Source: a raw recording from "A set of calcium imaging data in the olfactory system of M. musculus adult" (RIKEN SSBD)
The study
In vivo two-photon GCaMP imaging of sensory neurons, their axon terminals in glomeruli, and mitral/tufted cells, comparing activity during nasal airflow (natural breathing, artificial sniffing or continuous flow) and during odors at several dilutions.

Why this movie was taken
It is one trial of a benzaldehyde/valeraldehyde series comparing periodic with continuous airflow. It shows olfactory bulb mitral/tufted cells (dendrites in glomeruli, inferred); the GCaMP variant is not recorded. Inferred from the label: benzaldehyde 1:100 and periodic airflow, one artificial sniff per 0.6 s. Stimulus times are not recorded; odor onset at about 54 s is inferred from sampled trials of the series. Both panels show the same 509 x 24 µm strip. Top: fluorescence (gray, fixed contrast, lightly smoothed). Bottom: dF/F against the mean of 47-52 s, 4 µm blur: black no change, red +30%, yellow +80%, white +150% or more, blue -25%, cyan -50%. Excerpt of 47.0 to 68.8 s of a 76 s recording; 207 frames, 0.106 s apart, each the mean of 3 scans. There is no motion or bleaching correction, and detector offset is not subtracted, so slow drifts or movement can look like signal.

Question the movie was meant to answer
Does mitral/tufted fluorescence change during periodic airflow and around the inferred odor time, and if so where, when and in which direction?

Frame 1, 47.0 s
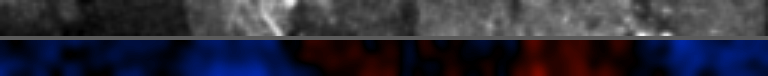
The strip most likely crosses several neighbouring glomeruli, where mitral and tufted cells spread their apical dendritic tufts and receive glutamate from olfactory sensory axons. In other work, each glomerulus collects axons expressing one odorant receptor, so cells sharing a glomerulus share their main input, while periglomerular and granule cells inhibit them. Sensory neurons can also respond to the mechanical force of airflow, so each artificial sniff may drive mitral/tufted cells without odor. GCaMP reports the calcium that enters through spikes and synaptic input, and it decays slowly enough to blur successive sniffs 0.6 s apart. The experiment asks how the inferred benzaldehyde pulse, near 54 s, adds to or suppresses this airflow-paced activity.

Now, before odor, the tissue is at rest or under airflow alone. Neuropil patches with fairly sharp borders differ in resting fluorescence, probably through indicator expression, depth or tonic activity, and the brightest contains an oblique process that is probably a dendrite. That patch and the one at the far end sit modestly below their own 47-52 s mean, while two patches between them sit slightly above. Neighbouring glomeruli may therefore be at different phases of the sniff cycle, but one frame cannot separate this from slow fluctuation or movement.

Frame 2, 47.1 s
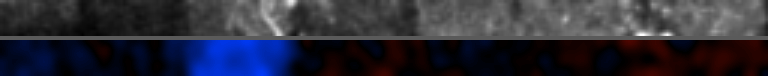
The tufts in the brightest patch, the one holding the oblique process, are losing calcium signal together. Their fluorescence drops from about 10% to about 20% below its own mean within 0.1 s. The fall fills the patch almost evenly and stops at its borders, as expected if mitral/tufted dendrites sharing one glomerulus follow a common input. Calcium is probably being cleared between airflow-driven bursts, though inhibition from periglomerular cells could contribute.

The far-end patch does the opposite, going from about 10% below its mean to slightly above it, while the patches between stay near baseline. These opposite changes argue against a simple shared brightness drift and fit glomeruli at different phases of the sniff cycle, but local movement remains possible. Neither change, seen once, can yet be told from slow fluctuation. Only recurrence every 0.6 s would tie either to airflow. Odor is not expected for about 7 s.

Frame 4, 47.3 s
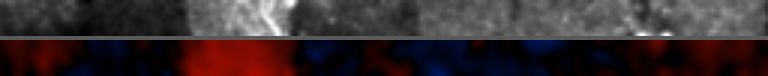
The mitral/tufted tufts in the brightest patch take up calcium again, probably because a new burst of sensory input has reached their glomerulus. Their fluorescence climbs from about 20% below its mean, through baseline, to about 16% above it within 0.2 s. The rise again fills the patch and stops at its borders, while the oblique dendrite-like process brightens without shifting. This favours shared synaptic drive over tissue movement, though a change in focus is not excluded.

The far-end patch acts earlier: it peaks about 0.1 s before this frame, at about 13%, and is already falling as the brightest patch rises. Its small earlier increase therefore now looks like the start of a transient rather than flicker. Such a lag fits glomeruli driven at different sniff phases, perhaps through differences in receptor input or local inhibition. The patches between them stay near baseline, so airflow drive, if this is it, is selective. Repetition at 0.6 s is still needed.

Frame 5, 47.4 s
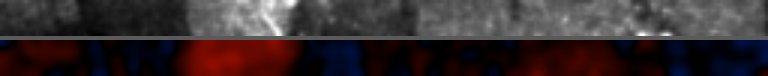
The tufts in the brightest patch hold their calcium rather than climbing further: after the steep rise of the last two frames, their fluorescence stays at about 15% above its mean, still filling the patch. Sensory input is probably tapering off, with calcium entry and removal roughly balanced near the top of the transient, although slow GCaMP kinetics could also round off the peak.

The far-end tufts have already passed through their transient and now lie slightly below their mean, so their lead over the brightest patch persists into the falling phase. That supports a difference in timing between glomeruli. However, a rise and fall within about 0.2 s is fast for many GCaMP variants, so a small focus movement remains an alternative there, although the fine texture of the patch does not shift sideways.

The neighbouring patch on the near side of the far-end one brightens weakly, by an amount close to flicker, and is not yet a response. Less than one 0.6 s sniff cycle has passed, so airflow locking remains untested.

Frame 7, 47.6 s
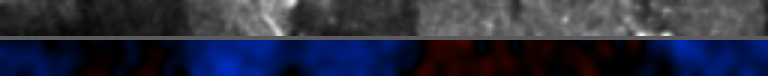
The mitral/tufted tufts in the brightest patch lose calcium quickly and together, falling from about 15% above their mean, through baseline, to about 12% below it within 0.2 s. The burst of input has probably ended, leaving extrusion and buffering to clear calcium, perhaps helped by local inhibition. This second trough comes about 0.5 s after the one at 47.1 s, and the far-end tufts are also low again 0.6 s after the start. That is the first hint of sniff-paced cycling, but one cycle cannot establish it.

The patch just before the far end brightens further at 47.5 s, to a little under 10%, then fades, so its earlier weak rise may be a later-phase transient. The dim patch beside the brightest one falls to about 10% below its mean too, so not all intervening patches stay near baseline. The oblique process stays in place, arguing against large lateral shifts, but such a fast fall leaves focus movement possible.

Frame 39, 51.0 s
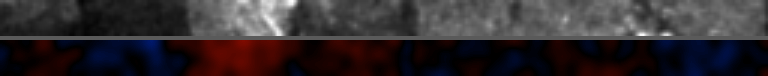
The tufts keep cycling at the sniff rate, with no build-up or adaptation evident before the expected odor. In the brightest patch, fluorescence again swings from about 17% below its mean at 50.7 s to about 13% above it at 50.9 s, close to the range seen at the start. That trough falls 3.6 s after the one at 47.1 s, or six 0.6 s sniffs, which strengthens the case for airflow pacing, probably through mechanically driven sensory input.

The glomeruli also keep their order: the far-end tufts peak about 0.1 s before the brightest patch, and the patch just before the far end brightens weakly, by about 4%, some 0.15-0.2 s after it. The repeats make that late rise credible. The dim neighbour on the far-end side weakly follows the brightest patch, and the near-end tufts cycle weakly in step with it. Stable, patch-specific phases argue against whole-field movement and fit differences in receptor input or local inhibition. The oblique process and surrounding texture look the same at peaks and troughs, so airflow-locked shifts of position or focus are a weaker explanation there.

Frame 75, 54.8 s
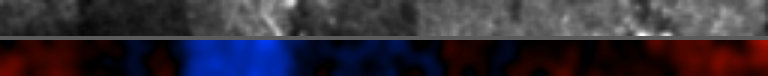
The mitral/tufted tufts are still following the sniff cycle, with no clear odor response although the inferred onset at about 54 s has just passed. In the brightest patch, fluorescence rises from a trough at 54.3 s to about 9% above its mean at 54.5 s, a weaker peak than most, then falls to about 17% below it now. That first trough comes 7.2 s after the one at 47.1 s, or twelve sniffs, so airflow pacing is holding. The far-end tufts again lead by about 0.1 s and are already rising here.

The dim neighbour on the far-end side of the brightest patch peaks about 0.1 s after it, at about 8%, within its airflow range. The near-end patch now brightens to about 7% after a dip one frame earlier, while the brightest patch, which it usually follows in step, is at its trough. That off-beat rise could be an early sign of odor drive, but a single peak this close to flicker needs repeating. Odor may not yet have reached the receptors, or the inferred onset may be slightly early.

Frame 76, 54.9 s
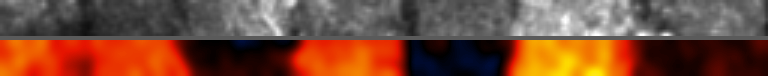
Odor drive has probably reached the glomeruli: mitral/tufted tufts in four patches take up calcium almost at once, well beyond their airflow-only range. Within 0.1 s the near-end patch, its dim neighbour and the dim patch on the far-end side of the oblique-process patch reach roughly 40-50% above their means. The patch just before the far end climbs highest, to about 60-80%. The near-end rise at 54.8 s now looks like the start of this response. Such speed fits a synchronous volley of sensory glutamate release carried in by one sniff.

The response is selective. The middle patch stays at or slightly below its mean, so its receptor may bind benzaldehyde poorly, or inhibition may offset its input. The oblique-process patch only recovers from its trough to near baseline, and the far-end tufts fall back, both as expected from the sniff cycle. Increases confined within patch borders argue against shared drift or movement, but persistence over later sniffs is still needed.

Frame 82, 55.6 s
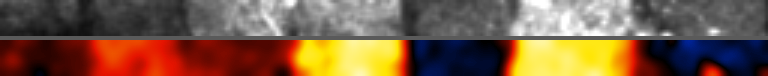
The odor response persists into a second sniff, with each glomerulus following its own time course. In the dim patch on the far-end side of the oblique-process patch, the tufts overtake the others, reaching 150% (the display ceiling) by 55.1 s and still holding about 90% now. Calcium probably outlasts the sniff there through stronger or longer receptor drive, or slow GCaMP decay. The near-end patch's dim neighbour peaks near 95% at 55.1 s and falls to about a third of that. The patch just before the far end reaches about 90%, falls by half, then climbs back to about 90% at 55.6 s, one sniff later, as expected from renewed input. The near-end patch decays to near baseline without rebounding.

The oblique-process patch reached about 33%, twice its airflow peak, so odor probably adds drive there too.

Far-end tufts miss their expected sniff rise and slip to about 5% below their mean, so their airflow drive is probably being lost, through reduced receptor input or lateral inhibition. Within them, a thin curved process and its bright end gain signal, probably a single activated neuron, though a focus shift could also reveal it.

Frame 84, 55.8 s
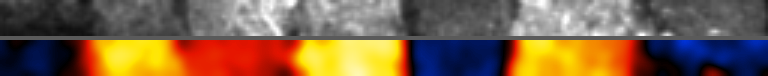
The odor-driven glomeruli respond to the second sniff in sequence. The tufts just before the far end hold close to 90% above their mean until 55.7 s, then fall to about 65% as the others rise. During airflow alone they peaked after the oblique-process patch and now they precede it, so odor has probably advanced their phase. In other work a stronger odor shortens mitral-cell response latency [PMC6306510]. The oblique-process tufts climb from about 15% to nearly 30% above their mean, close to their first odor peak, which supports added odor drive. The near-end patch's dim neighbour more than doubles, to about 75%. The dim patch on the far-end side dips throughout, from about 90% to 75%, then recovers to about 95%, so it too is renewed by the sniff, on top of a high plateau.

The middle patch sinks slightly, to just under 10% below its mean; "poor binding" alone does not explain a fall, so inhibition or lost sensory drive is more likely. The near-end tufts also slip just below their mean, and the far-end tufts stay low while the bright end of their process fades.

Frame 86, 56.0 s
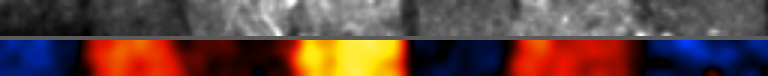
The odor-driven glomeruli are coming off their second sniff response, each at its own rate. The oblique-process tufts lose nearly all their added calcium, falling from about 30% above their mean to about 5% in 0.2 s. The near-end patch's dim neighbour drops by half, to under 40%, and the patch just before the far end falls further, from about 65% to below 30%. The sensory volley has probably ended, with calcium clearance and perhaps local inhibition shaping the fall.

The dim patch on the far-end side of the oblique-process patch still holds about 80%. With neighbours decaying this fast, slow GCaMP kinetics alone now look a weaker explanation there; longer receptor drive or mitral/tufted firing is more likely, though indicator level may differ.

The middle patch recovers about halfway to its mean as its neighbours decline, a shift of only about 5%, which fits sniff-timed inhibition or its own weak airflow phase. The near-end tufts instead sink to about 10% below their mean, turning from brief excitation to suppression, and the far-end tufts stay about as low.

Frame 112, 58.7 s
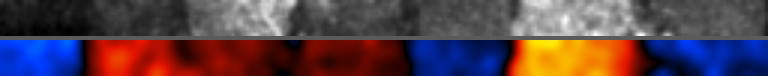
By the later sniffs, the glomeruli have split into a group still driven on each sniff and a group held suppressed. The dim patch on the far-end side of the oblique-process patch has adapted most: its tufts drop from about 80% to 25% within 0.3 s of 56.0 s, then settle into a cycle of roughly 10-35%, peaking about 0.15 s after the oblique-process patch. Receptor desensitisation, reduced transmitter release or growing inhibition could explain this. The patch just before the far end adapts gradually: it still leads the others, but its sniff peaks decline from about 80% to 60%, with troughs near 20%. The near-end patch's dim neighbour cycles between about 10 and 40%, while the oblique-process tufts are back near their airflow-only range.

The near-end tufts sink to about 25% below their mean, the far-end tufts to 15% and the middle tufts to about 12%. Near-end and far-end tufts also lose the sniff cycle they had under airflow alone, so lost sensory drive is a good candidate. In other work, suppressed mitral/tufted calcium is nearly always accompanied by reduced glutamate input, with little sign of lateral inhibition [PMC8059884]. Inhibition remains possible, and slow drift may contribute.

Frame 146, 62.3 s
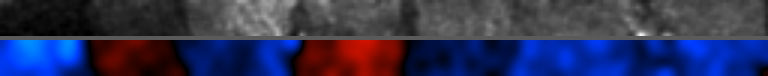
Odor drive has probably ended, because the strongest responder falls silent abruptly. Tufts just before the far end kept answering each sniff, with peaks declining from about 60% to 50%, until a last peak at 60.5 s; the next one never comes, and by 61.3 s they lie about 10% below their mean, with almost no sniff modulation now. The near-end patch's dim neighbour drops to about 5% at the same time. Airflow persists, since the oblique-process tufts still cycle, with a trough near 62.1 s, 25 sniffs after the one at 47.1 s. However, they now swing between about 30% and 10% below their mean, so their fluorescence is depressed overall, perhaps through lingering inhibition or receptor fatigue.

The dim patch on the oblique-process patch's far-end side instead rises to about 35% at 61.0 s, then settles at 15-25%, so its activity outlasts the others', suggesting slow odor clearance or persistent mitral/tufted firing. The middle patch recovers from about 15% to 7% below its mean as the strong drive stops, as if released from inhibition. Near-end and far-end tufts stay low, which favours slow-recovering suppression, or drift, over inhibition needing the strongest responder's ongoing activity.

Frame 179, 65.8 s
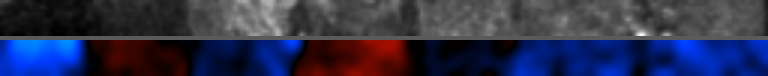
The glomeruli are returning to airflow-driven activity, but unevenly. The oblique-process tufts now nearly regain their mean at the sniff peak, 65.3-65.4 s, having reached only about 10% below it around 62.3 s. They then fall to roughly 20-25% below, so their airflow response is partly restored, as expected if lingering inhibition or receptor fatigue is fading.

Tufts just before the far end regain a weak cycle, from about 15% to 5% below their mean. They peak about 0.2 s after the oblique-process patch, their order before odor, which supports the idea that strong odor drive had advanced their phase. The middle patch is back near its mean.

The dim patch on the oblique-process patch's far-end side stays raised but lower, at about 10-20%, easing slowly since 62.3 s. Slow odor clearance, persistent firing or baseline drift would each fit. Near-end tufts remain about 27% and far-end tufts about 15% below their means without clear sniff modulation; long-lasting suppression remains possible, but drift or bleaching cannot be excluded.

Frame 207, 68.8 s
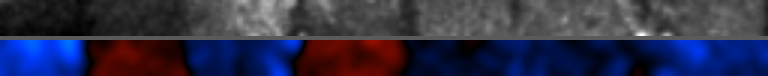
The mitral/tufted tufts are largely back under airflow drive, about as far as this excerpt shows. The oblique-process tufts just reach their mean at 68.4 s, then fall to roughly a quarter below at 68.7 s, 36 sniffs after the 47.1 s trough. Their airflow response has partly recovered, with a cycle about two-thirds its original size around a baseline still some 10% low, and tufts just before the far end again reach their mean about 0.2 s later.

The dim patch on the oblique-process patch's far-end side stays raised and swings in this last sniff from about 27% to 11% above its mean, peaking around 68.4 s. Averaged over the last few sniffs, its cycle is no larger than before odor, so ordinary airflow input on a raised baseline explains it. Lingering odor or persistent firing could keep that baseline up, as could drift.

Far-end tufts rise weakly at 68.5 s, to about 5% below their mean, after rather than before the oblique-process patch, but one small peak cannot establish a phase change. Near-end tufts remain about 20-25% low, so suppression or drift there has outlasted the odor response.

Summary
The strip probably crosses several glomeruli, where mitral/tufted tufts receive sensory-axon glutamate and local inhibition shapes their calcium. From 47 to 54.8 s the oblique-process tufts cycle every 0.60 s, from up to 20% below to about 16% above their mean. The far-end tufts lead them by about 0.1 s, and the patch just before the far end follows by about 0.2 s.

At 54.9 s four patches gain calcium almost together. The dim patch on the oblique-process patch's far-end side reaches the 150% ceiling by 55.1 s, and the patch just before the far end reaches about 90%. The near-end patch responds for less than a second, then falls below its mean from about 55.8 s. By 58.7 s some patches still follow sniffs above their means, while near-end tufts are suppressed by about 25%, far-end by 15% and middle by 12%. Near-end and far-end tufts also lose their airflow cycle.

The last odor-driven sniff peaks at 60.5 s and the drive has collapsed by about 61 s, probably because odor ended. Airflow cycling then recovers partly in the oblique-process patch and the patch just before the far end by about 68.4 s, while near-end and far-end tufts stay low.

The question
Largely answered. Fluorescence changes during airflow: the oblique-process patch cycles by about 16% either side of its midpoint, the far end by 9% and other patches by 2-5%. The same field has no such cycle before odor in two continuous-airflow trials, but has it in two other periodic trials, so sniff airflow paces it. Texture does not move between peaks and troughs in the oblique-process patch, making movement unlikely there. Around the inferred odor time, four patches rise sharply at 54.9 s and the oblique-process patch joins modestly. The middle and far-end patches go down, and the near-end patch rises then falls. Onset at 54.7-54.9 s and collapse near 61 s recur in all five trials compared. Exact sniff phase and odor latency stay unknown, because stimulus times are not recorded. The middle patch's small suppression is absent in one of the two continuous-airflow benzaldehyde trials.

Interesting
1. Near-end tufts switch from excitation to lasting suppression. Both continuous-airflow benzaldehyde trials also excite them briefly and leave them about 15% low afterwards, while both valeraldehyde trials excite them throughout with little later suppression. This odor dependence argues against bleaching. Their airflow cycle disappears too, as does the far end's, which persists under valeraldehyde. Lost sensory drive may matter more than lateral inhibition, since suppressed mitral/tufted calcium usually comes with reduced glutamate input [PMC8059884]. Fairly sure of the suppression, unsure of the cause. Test: image sensory terminals in the same glomeruli, block GABA receptors locally, and include blank trials.

2. The patch just before the far end shifts about 0.2 s earlier in the sniff during odor, while the oblique-process patch barely shifts, and returns to its late phase by about 65 s. Under valeraldehyde, which does not excite it, it moves by 0.05 s or less. Strong input may advance firing phase, letting timing carry odor strength. Fairly sure of the shift. The odor itself may be pulsed, so pulse timing could contribute. Test: record sniffs and odor with faster imaging across dilutions.

3. The dim patch on the oblique-process patch's far-end side stays 10-25% raised after others collapse. It stays raised, less strongly, in both other benzaldehyde trials and not after valeraldehyde, which makes drift less likely. Lingering odor or persistent firing could explain it; some glomeruli have glutamate signals that return slowly after odor ends [PMC8059884]. Moderate confidence. Test: measure odor with a photoionisation detector and record for longer.

